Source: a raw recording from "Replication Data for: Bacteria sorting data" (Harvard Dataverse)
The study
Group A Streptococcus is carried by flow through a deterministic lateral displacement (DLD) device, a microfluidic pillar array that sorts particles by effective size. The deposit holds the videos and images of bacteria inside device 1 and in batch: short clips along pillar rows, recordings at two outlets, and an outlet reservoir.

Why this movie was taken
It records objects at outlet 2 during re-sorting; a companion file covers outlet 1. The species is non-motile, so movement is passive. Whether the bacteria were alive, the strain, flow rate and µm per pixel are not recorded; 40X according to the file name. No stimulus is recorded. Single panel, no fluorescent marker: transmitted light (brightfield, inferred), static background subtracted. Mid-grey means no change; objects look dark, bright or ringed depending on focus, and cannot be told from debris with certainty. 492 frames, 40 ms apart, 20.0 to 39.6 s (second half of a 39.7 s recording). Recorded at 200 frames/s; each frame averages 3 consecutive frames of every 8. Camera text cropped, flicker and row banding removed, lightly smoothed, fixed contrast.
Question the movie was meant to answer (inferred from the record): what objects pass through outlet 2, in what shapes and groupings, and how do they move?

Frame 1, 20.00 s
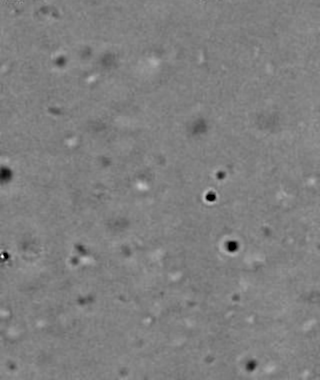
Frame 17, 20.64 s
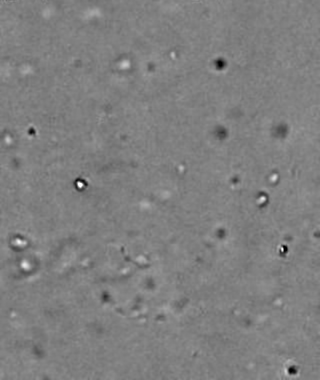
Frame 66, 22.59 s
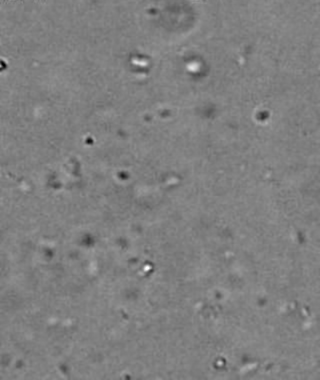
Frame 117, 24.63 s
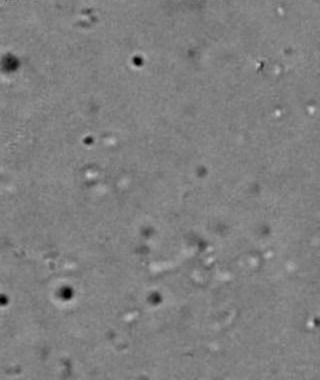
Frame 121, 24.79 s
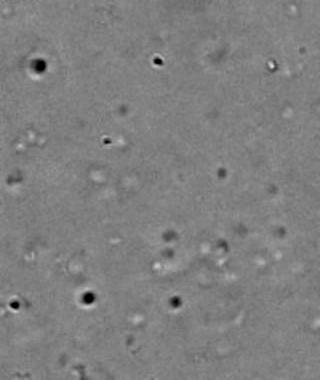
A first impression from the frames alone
Bodies seem to travel in several roughly evenly spaced lanes that persist for the whole recording. Seen: from 20 s to 39 s, bodies concentrate repeatedly in about five or six bands running along the flow, separated by roughly one sixth of the field, with emptier strips between them (clear at 20.56, 27.07, 28.38, 36.65 and 39.12 s). The band just off mid-channel toward the channel side is the most crowded. The notes mention shared paths but no spacing. Established: in laminar flow, particles stay on their streamlines. Inference: the lanes may be a downstream imprint of the pillar gaps, with pillar wakes appearing as depleted strips, so a body's lane could record the gap it left and thus its displacement history.

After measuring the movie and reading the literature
Sorted bacteria leave in separate, lasting lanes
Objects (probably Streptococcus) leaving a microfluidic pillar sorter do not fill the outlet evenly but travel in lasting lanes with sparsely used strips between, at both outlets filmed; the spacing looks roughly even at outlet 2 but not demonstrably at outlet 1, and the upstream cause is out of view.

The test that would settle the cause, comparing lane spacing with pillar pitch, cannot be run: there is no scale, drawing or upstream view. Even spacing did not replicate at outlet 1.

Group A Streptococcus cannot swim, so where an object lies across an outlet is set by flow and by what it met upstream. Lanes are plainly there in 2 of 2 movies. In outlet 2, variation over time falls into bands. I tracked 676 objects and straightened the fanning paths; 614 positions have a 59 px period that exceeds 500 lane-free resamples and 500 resamples preserving one-second clumps. Lanes persist in all four quarters (r 0.45-0.64). There are seven, one split in two, rather than five or six. With the split lane merged, spacing is more regular than chance (0.1-3%); counted as two lanes it may not be (0.7-51%).

Outlet 1 has lanes too (r 0.73-0.79), but its period is 71-72 px, poorly determined (37-75), and its spacing is indistinguishable from random.

Could processing make this? The variation map is a projection over time and the images project depth, but the lanes rest on individual tracks. Averaging three of eight frames blurs mainly along flow, not across it. Row-banding removal cannot create sloping tracks. Background subtraction hides fixed posts, so the cause may have been erased. Only 20 s of outlet 2 was seen, and tracking needed 15 frames and 25 px of travel, so faint or near-stationary objects are missed.

The likeliest explanation is stream tubes from separate upstream openings, perhaps pillar gaps (about 0.5) or outlet channels and posts (about 0.35). Whether strips are slow wakes is unclear: strip objects are slower in outlet 2 (2.31 against 2.93 px/frame, 27 against 401 tracks) but not overall in outlet 1, and depth confounds both. Lanes differ slightly in peak contrast, without order, so a record of sorting history is unsupported.

In 6 of 8 outlet 2 lanes, objects on the upper edge are faster; in outlet 1 none of 6 shows this and one trends the opposite way. Tilted sheets in depth are possible, but oblique illumination is not excluded.

The source paper was not found. The nearest paper opened, PMC13118485, reads lateral position after a DLD array at outlet scale; PMC7770818 states the streamline principle. What is left as new is a description of lasting lanes in these outlets, as laminar flow would lead one to expect, not a mechanism.

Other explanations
1) Parallel outlet channels or support posts near the outlet set the lanes: not excluded, about 0.35; no view upstream. 2) Row-banding or background-subtraction artefact: under 0.02; lower lanes slope and consist of moving tracked objects in both movies. 3) Chance clumps or trains: under 0.03; the pattern exceeds 500 block-shift resamples that keep 1-s clumps, in both movies (outlet 2 25.8 against 20.9; outlet 1 30.4 against 23.4). 4) Self-ordering by hydrodynamic forces: about 0.05; untested, thought unlikely in slow flow. 5) For outlet 2's within-lane gradient: oblique illumination shifting defocused images, not excluded. Outlet 1 lacks the gradient, which counts against it only if the optics were the same; near-constant straightened y within tracks (-0.32 px) is not a test, because the fitted field absorbs a shared shift.

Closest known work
PMC13118485 (opened), the nearest: a DLD study whose device was earlier used for bacterial-cluster sorting, with an observation area after the array where lateral positions are imaged. Same: position after the array as a readout. Differs: microspheres at 2x; routing to three outlets; no lanes at gap scale in the passages read. Whether it is the same device is unknown. PMC7770818 (opened): review stating that flux through each gap divides into streamlines that particles follow or leave; the principle, not outlet lanes. PMC4985627 (abstract only): out-of-plane motion in gravity-driven DLD. Left as new: only the description of persistent lanes within the outlets of this bacterial recording.

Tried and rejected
My earlier statement that strips show no velocity deficit was withdrawn after a check. My matching of the two outlets' pitches was withdrawn: it needed an assumed missing lane. Lane-specific size: slight, unordered differences. Vertical motion: among 653 outlet 2 tracks 130 go dark to bright, 1 the reverse, 522 neither; among 685 in outlet 1, 248, 2 and 435. Most tracks slow between halves (98% and 95%). Relative slowing depends weakly on peak contrast in outlet 2 (rho 0.19, p=0.02; brightest fifth -1.02 against -0.88 per s) and not in outlet 1 (rho -0.02), but strongly on position along the flow (rho -0.70 and -0.49). This leans to flow-imposed motion over sinking but decides neither. Scaling to a 95 um pitch: untestable.

